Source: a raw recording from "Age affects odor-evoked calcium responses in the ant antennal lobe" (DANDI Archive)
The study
The authors image calcium in the antennal lobe of living clonal raider ants (Ooceraea biroi) and ask whether odour coding differs between young, nurse-like ants (about two weeks old) and older, forager-like ants (about two months old). Ants received one of five general odorants, one of two alarm pheromones, or paraffin oil solvent.

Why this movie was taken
It is one of many recordings in that set, not chosen for what it shows. The ant is a 60-day-old clonal line B worker (ie1-DsRed, ObirOrco-QF2, 15xQUAS-GCaMP6s) given 48% ethanol, a general odorant, triggered from 2.4 to 7.4 s. GCaMP6s reports calcium in Orco-positive olfactory sensory axons in the glomeruli. Right antennal lobe; up is lateral, right anterior. Top row: mean of 4 planes, 25-70 µm deep; bottom row: mean of 4 planes, 85-130 µm deep. Left: fluorescence, with separate contrast per row. Right: dF/F against the first 3 volumes (dark grey none, brighter a rise, black a fall). 40 volumes, 1.21 s apart, 0 to 47.18 s; 0.385 µm per pixel. Only 8 of 33 planes are used, so some glomeruli are missed. Planes are aligned in x and y; depth motion and bleaching are uncorrected and can cause mottling or dimming.

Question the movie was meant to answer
Does calcium in the sensory axons change around the ethanol stimulus in this older ant, and if so where, when and in which direction?

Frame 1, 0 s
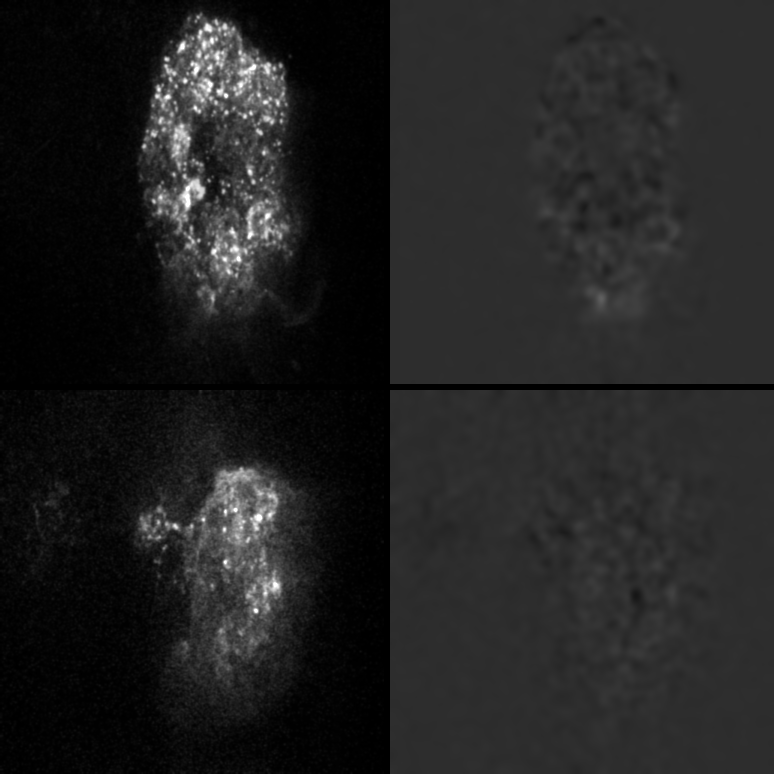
The Orco-positive sensory axons of this ant's right antennal lobe are at their pre-odour baseline. Their cell bodies sit in the antenna, where odorant receptors paired with the co-receptor Orco form ligand-gated cation channels. Work in insects shows that neurons sharing a receptor generally converge on one glomerulus, where they synapse onto projection neurons and local interneurons. Firing opens voltage-gated calcium channels in the terminals, so GCaMP6s reports presynaptic input, with its slow decay outlasting brief spiking. Clonal raider ants have about 500 glomeruli, and an odour typically recruits only a few.

In the shallow planes, punctate axon terminals pack a rim of glomeruli around a dimmer core, probably tracts and neurites lacking the reporter. Deeper, a main cluster remains, and a thin axon bundle appears to link it to a separate glomerulus on its posterior side. Resting brightness mixes reporter level, axon density and baseline calcium, so brighter glomeruli are not necessarily more active.

The dF/F is nearly flat, with a slight rise at the medial edge of the shallow planes; before any odour, this may be spontaneous activity or depth motion. Ethanol, triggered at 2.4 s, will test which glomeruli, if any, change.

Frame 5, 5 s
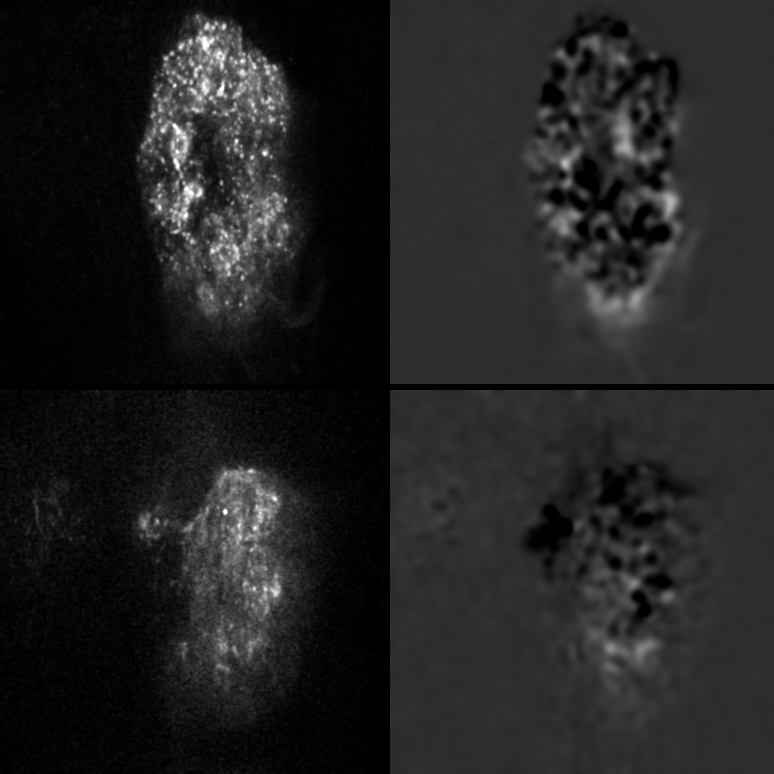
The ant's brain has probably shifted in depth about 2.4 s after the ethanol trigger, so a sensory response cannot yet be read cleanly. The axons stay near baseline through the volume at about 3.6 s, then by 4.8 s rises and falls are interleaved throughout both depth ranges. The resting anatomy changes too: different terminals come into view, and a shallow posterior glomerulus now shows a ring-like outline. Calcium would brighten or dim the same terminals rather than swap them. Muscles moving the antennae, mouthparts or gut may have pushed the brain; one event cannot show whether ethanol triggered this.

Medial terminals brighten in both depth ranges, while the separate posterior glomerulus dims. Odour-driven influx or suppressed firing could contribute, but the medial edge was already fluctuating before ethanol, which favours movement as the cause of its slight rise at 0 s. A calcium response should rise and decay within the same recognisable glomerulus.

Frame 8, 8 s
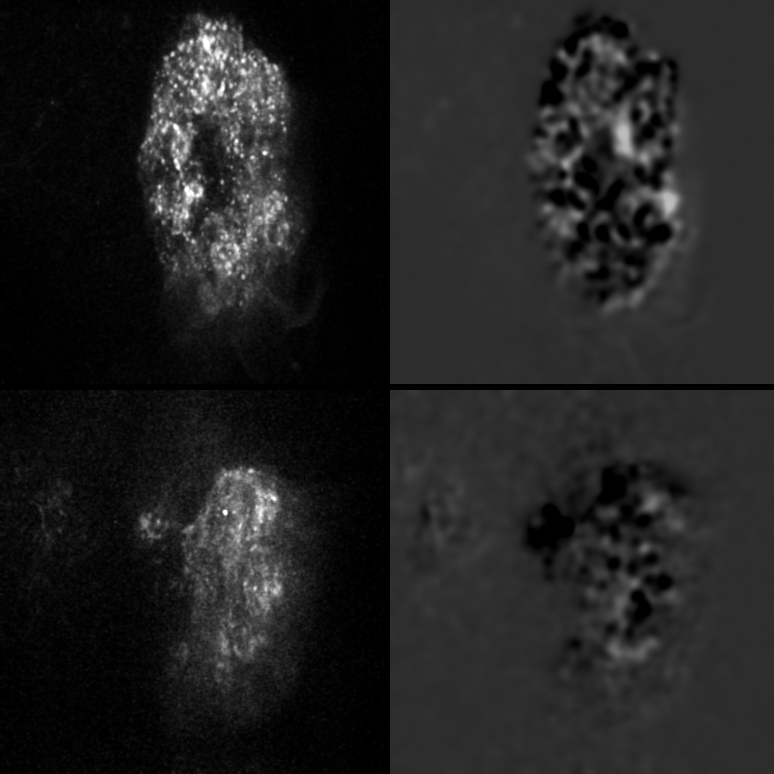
The deep axons at the anterolateral end of the main cluster give the first candidate ethanol response, while the brain holds its new depth instead of springing back. These terminals did not change when the brain jolted at 4.8 s. They then brightened in place, by about 12% at 6.0 s and 30% by 9.7 s, starting inside the odour pulse. Calcium entering terminals driven by ethanol-sensitive receptors would build like this, although a slow residual drift in depth cannot be excluded.

Elsewhere motion still dominates. The patchwork of rises and falls barely changes through the rest of the pulse, and the separate posterior glomerulus stays dim, as expected if different terminals still occupy each plane. The diffuse medial rise fades in the shallow planes and weakens in the deep ones. The glow crosses glomerular borders, and a faint curved structure beyond the anteromedial edge also changes, so continuing tissue movement explains it better than adapting calcium.

Two shallow patches, at the anterior edge and beside the dim core, strengthen modestly, but both first appeared with the jolt itself. They are weaker candidates, because low resting fluorescence exaggerates dF/F when brighter axons move in.

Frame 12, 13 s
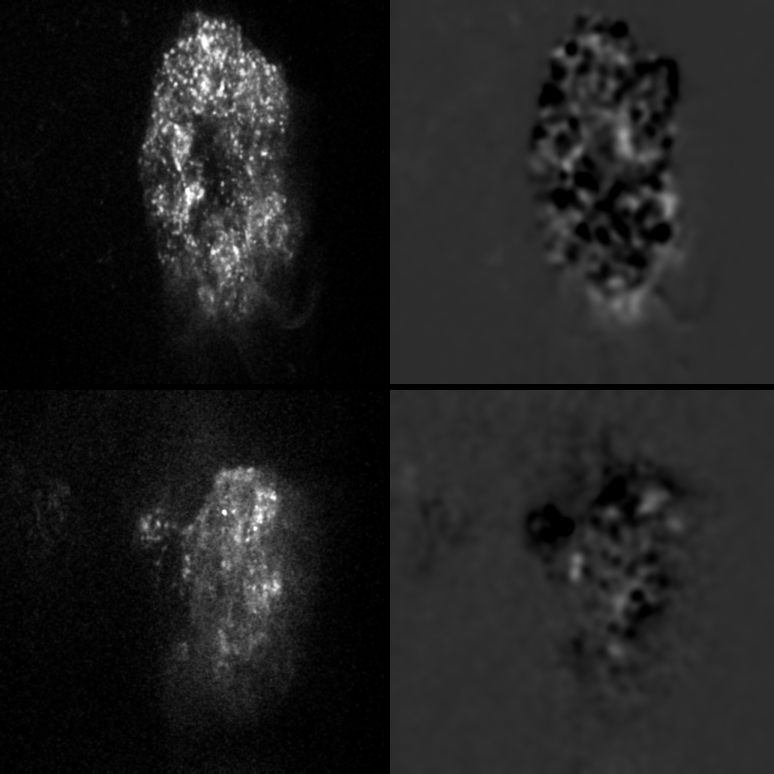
The axons of a short column on the posterior margin of the deep main cluster begin to brighten at 13 s, about 6 s after the odour should have ended. The column had stayed at or below baseline until 12 s, through the jolt and the hold that followed. Its puncta now emerge at fixed positions and it is about 20% above baseline. Late calcium entry or bright terminals slipping into the imaged depth could produce this, and one volume cannot separate them.

The brain probably shifts modestly in depth at the same time. The shallow posterior glomerulus loses some of its ring-like outline, and medial terminals brighten again in the shallow planes but not in the deep ones. The thin axon bundle remains dim, at about half its starting brightness, as it has been since the jolt.

The anterior-edge patch fades from about 11 s and the core patch with it as the mottling softens, so displacement explains both. The deep anterolateral terminals hold most of their rise, about 25% above baseline. Lingering odour, slow GCaMP6s decay or continued firing could sustain that. The separate posterior glomerulus remains below baseline, and displacement still explains this more simply than suppression.

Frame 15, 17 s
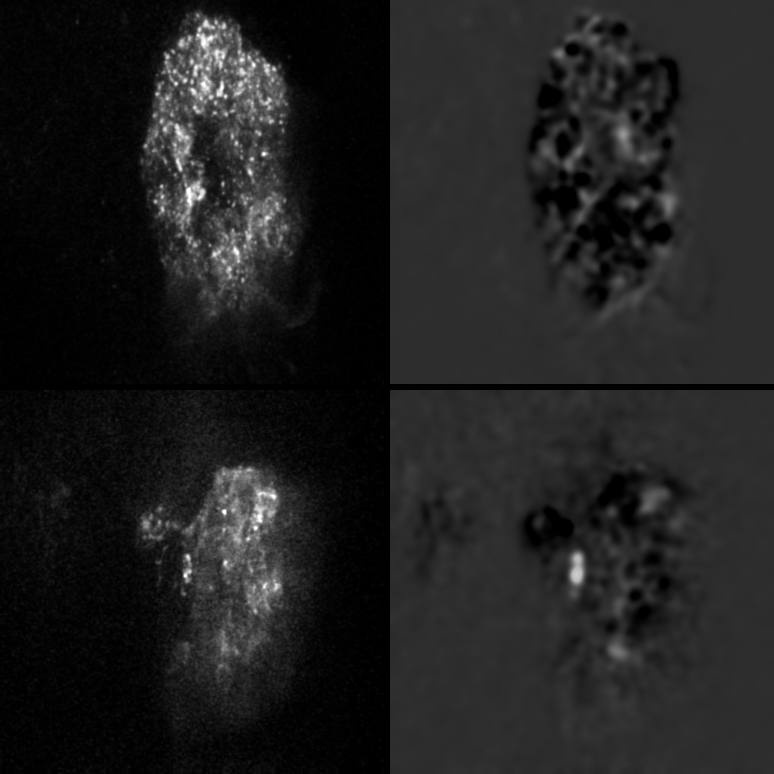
The axons in the deep posterior column are gaining fluorescence fast, to about 1.8 times their starting level at 17 s, which fits calcium entering terminals but may include a change of depth. The same separate puncta strengthen in place, as expected if calcium rises in terminals that stay put. The thin axon bundle beside the column recovers slightly, so some fibres may be re-entering these planes. The rise comes almost 10 s after the odour should have ended, later than direct receptor drive would normally predict, so spontaneous or indirectly driven activity is more likely than a primary ethanol response.

The deep anterolateral terminals remain raised, now about 30% above baseline, so the change that began during the pulse outlasts it. Slow clearance or persistent odour could hold it there.

In the shallow planes, the medial glow persists to about 16 s and is then abruptly replaced by dimming and a thin oblique strand, too sudden for GCaMP6s decay alone to be likely. The separate posterior glomerulus stays below baseline. If depth alone explains the column, it should fade whenever the brain returns towards its starting position, where no column was visible.

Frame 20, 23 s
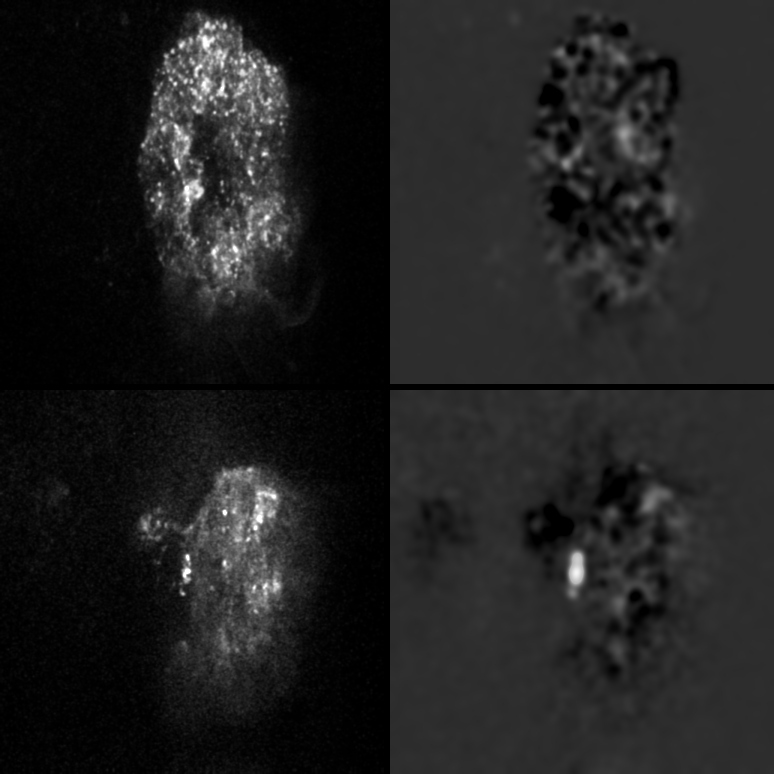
The ant's brain is probably rocking between two nearby positions, but the deep posterior column now rises in a way rocking alone does not explain. In the shallow planes, the strong mottling, oblique strand and curved structure beyond the anteromedial edge persist to 19 s, weaken at 21 s, return almost unchanged at 22 s and weaken again by 23 s. Neural activity would be unlikely to recreate the same pattern across many glomeruli and a structure outside the lobe. Rhythmic muscle contraction or haemolymph pumping could drive this, but one volume per 1.21 s is too slow to identify the rhythm.

The column climbs from about 1.8 to 2.4 times its starting level. It is brightest at 21 and 23 s, when the brain lies nearest its starting position, although the column was absent at the start. Position therefore modulates the signal, but calcium building up in the terminals, or a slow local drift, must add to it.

Two other sites also ignore the rocking. The deep anterolateral terminals stay about 35% above baseline. A compact posterior patch of shallow axons has dimmed gradually since the odour pulse, to about 70% of its starting fluorescence, which could mean falling resting calcium or a slow loss of axons from the plane. The separate posterior glomerulus stays below baseline.

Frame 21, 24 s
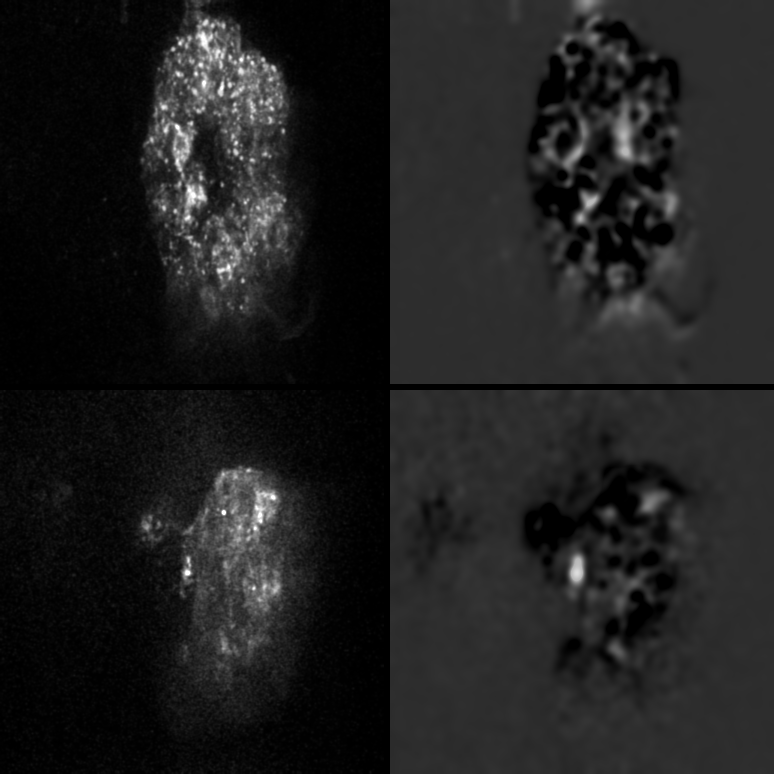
The ant's brain has probably made another abrupt movement within a single volume, about 17 s after the ethanol should have ended. In the shallow planes, terminals dim across much of the lobe while narrow strips beside the core brighten, and the posterior glomerulus regains a sharp ring-like outline. Tissue beyond the lateral and medial edges brightens too, and the curved structure past the anteromedial edge gains adjacent dark and bright margins, the mark of an object displaced rather than one changing its calcium. The shallow pattern resembles the displaced positions at 19-22 s, so this looks like a larger swing of the same motion.

In the deep planes, the posterior column drops to about 1.9 times its starting level, and the thin bundle and the separate posterior glomerulus become fainter with it. This joint loss suggests they are partly leaving the imaged depths together; presynaptic calcium clearing from the column alone would spare its neighbours.

The deep anterolateral terminals hardly change through the same jolt, still about 36% above baseline. A signal that jolts neither create nor remove is more likely to be calcium, so these axons remain the best candidate for a response that began during ethanol.

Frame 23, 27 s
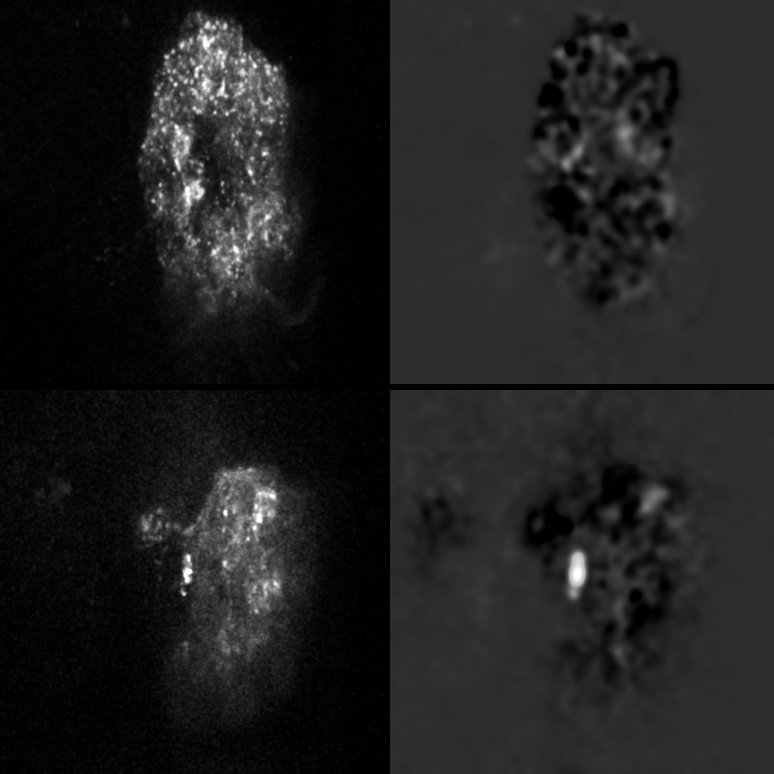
The ant's brain is probably easing back toward its starting position after the abrupt movement, more slowly than it left. In the shallow planes, the lateral glow has largely gone by 25 s, while the medial glow fades more gradually and is gone by 27 s. The curved structure is still there in the fluorescence but has almost lost its dark and bright margins in the dF/F, so it is again near its pre-odour position. The widespread dimming softens too, so it was mostly displacement rather than silenced axons.

The posterior column recovers and reaches a new high, about 2.8 times its starting level. If displacement alone made it bright, this return should dim it. Slow calcium entry into these terminals is therefore more likely, perhaps from spontaneous firing. However, the thin bundle and separate posterior glomerulus become clearer with it, and that glomerulus stays below baseline, so the deep tissue has not fully returned and slow local drift remains possible. Nearly 20 s after odour offset, a direct link between the column and ethanol is doubtful. The deep anterolateral terminals remain raised as the brain returns, as they did when it left.

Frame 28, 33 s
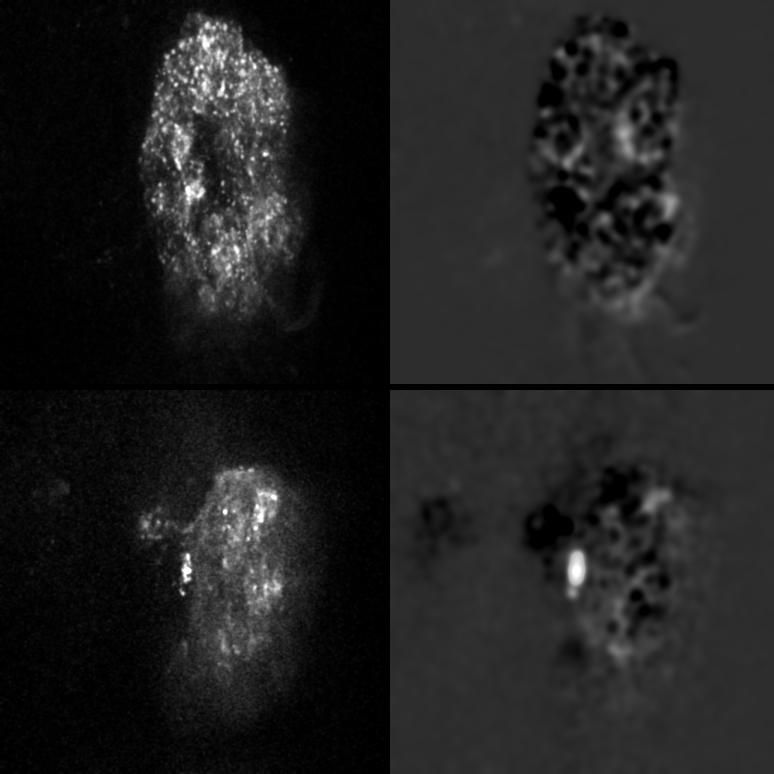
The ant's brain has probably slipped back into a displaced position, so the easing back I described at 27 s was only brief. By 28 s, dark and bright patches again interleave across the shallow glomeruli, and the curved structure beyond the anteromedial edge regains its margins in the dF/F. The medial rise appears with them, weakens at 30 s, then strengthens through 33 s, when a diffuse glow also reaches the medial deep tissue. Because it crosses glomerular borders and fluctuates with a structure outside the lobe, movement explains it better than renewed axonal firing.

The posterior column dips to about 2.2 times its starting level as the brain slips, then climbs back to about 2.8 while the displacement lasts. Part of its brightness thus depends on position, and part keeps growing. Sustained calcium would fit the growth, perhaps spontaneous or from damaged axons that cannot extrude it. However, a faint group of fibres farther posterior has faded progressively since about 11 s, to roughly a third of its starting level. Opposite slow changes on the posterior side could also mean that this tissue is drifting or tilting gradually.

The deep anterolateral terminals remain about 40% above baseline. They alone combine an onset during ethanol with little dependence on the jolts.

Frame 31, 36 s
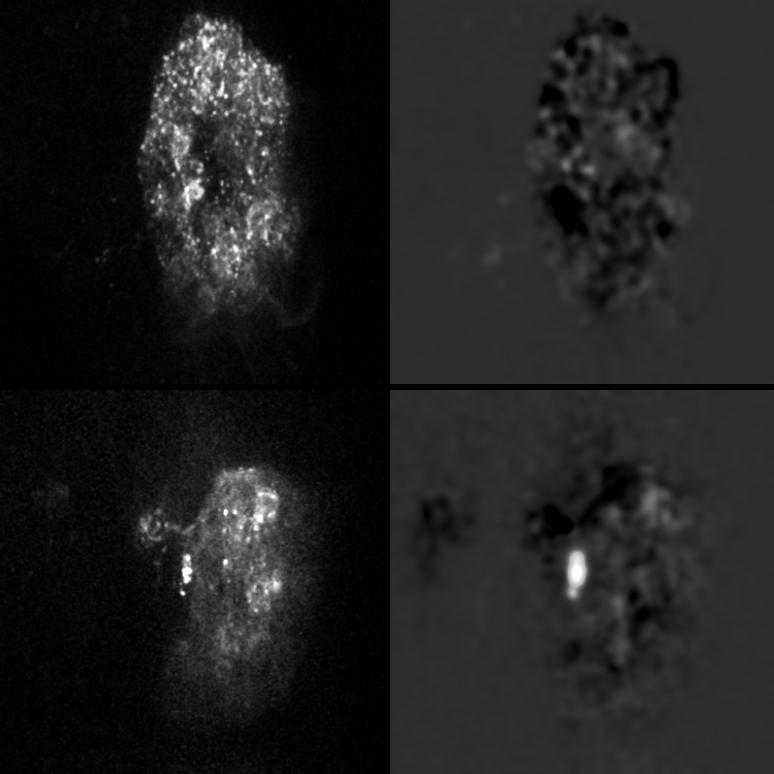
The ant's brain is probably easing back toward its pre-odour depth again, gradually over three volumes rather than in a jump. In the shallow planes the mottling softens steadily, the medial rise fades, and by 36 s the curved structure has almost lost its margins in the dF/F. Ring-like outlines sharpen in the posterior and anteromedial glomeruli, so different sections of these axon terminals are in view. Against this return, the compact posterior patch of shallow axons stands out more clearly, at about two thirds of its starting fluorescence, so general realignment does not remove its dimming.

In the deep planes the medial glow subsides and the separate posterior glomerulus, now more ring-like, loses some of its dimming. The posterior column reaches about three times its starting level with distinct puncta, while the shallow lobe is nearly back where no column was seen at the start. Sustained calcium in these terminals is therefore more plausible than a simple offset of the whole brain. However, faint points of fluorescence have also come into view just posterior to the shallow lobe, and a dark band follows the bundle into the main cluster, so a slow local shift of posterior tissue is still possible. Nothing here ties the column to ethanol, about 29 s after odour offset.

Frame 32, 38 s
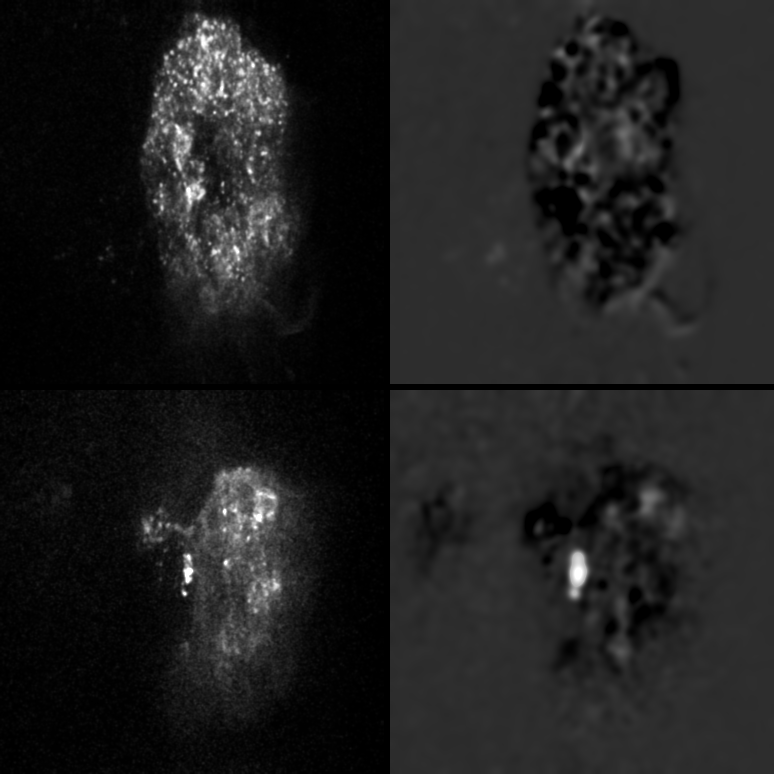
The ant's brain has probably jolted out of alignment again within one volume, ending the gradual return described at 36 s, though less strongly than at 24 s. The shallow glomeruli lose their crisp ring-like outlines as the mottling sharpens across the lobe. The curved structure beyond the anteromedial edge regains paired bright and dark margins in the dF/F, which again points to displacement. Slow easing followed by a fast departure also occurred around 24-28 s, perhaps because muscle contraction pulls the brain and the tissue then relaxes, though no muscle is visible here.

In the deep planes, the separate posterior glomerulus breaks into puncta without a net loss of brightness, so a different section of its axons is probably in view. The dark band along the bundle softens, and the posterior column loses only a small part of its signal, still about 2.9 times its starting level. The deep anterolateral terminals also change little. Their independence from a jolt that rearranges the shallow lobe keeps sustained calcium plausible at both sites, but terminals extending through depth could also tolerate such shifts. The column's persistence about 30 s after odour offset still does not establish an ethanol response.

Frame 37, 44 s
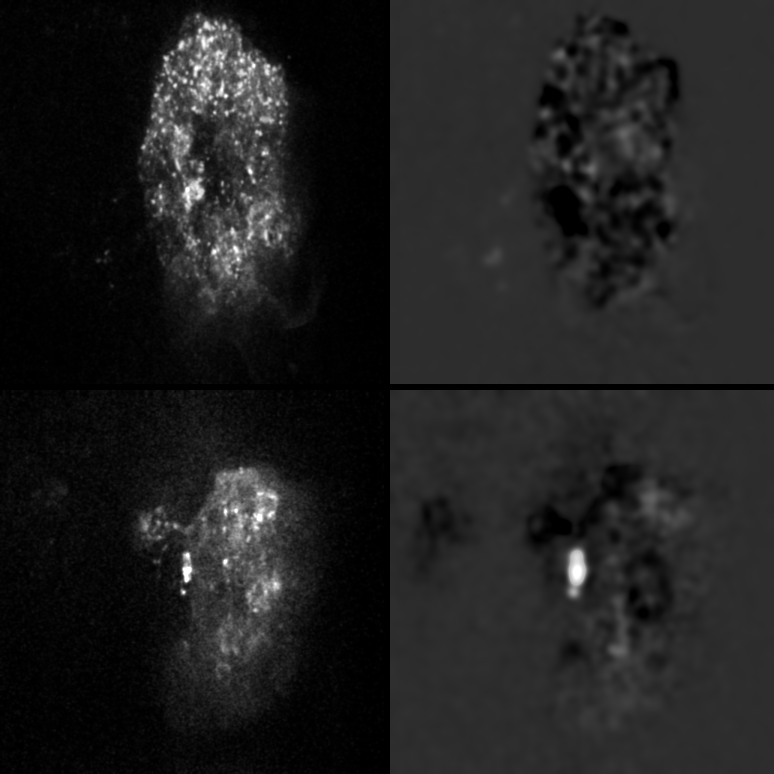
The ant's brain is probably easing back toward its pre-odour position for a third time, over several volumes after the fast jolt at 38 s. This repeat supports the guess of a quick muscle pull followed by slow tissue relaxation, although the cause remains unseen. The curved structure beyond the anteromedial edge loses most of its bright and dark margins in the dF/F by 42-44 s, and the shallow mottling softens with it. In the deep planes, the separate posterior glomerulus regains its ring-like outline, but its brightness holds near three quarters of baseline.

Two posterior changes ignore this return. The compact patch of shallow axons has stopped falling and holds near 60% of its starting fluorescence, and the deep column has stopped rising and holds near three times its own. Such plateaus suit calcium settling at new levels, but a slow posterior shift that has come to rest would look similar. About 36 s after odour offset, neither has the timing of an ethanol response, because the column began after the pulse and the patch has fallen so slowly.

The deep anterolateral terminals have declined to about 20% above baseline, as expected if calcium raised during the odour is slowly clearing, although bleaching may contribute.

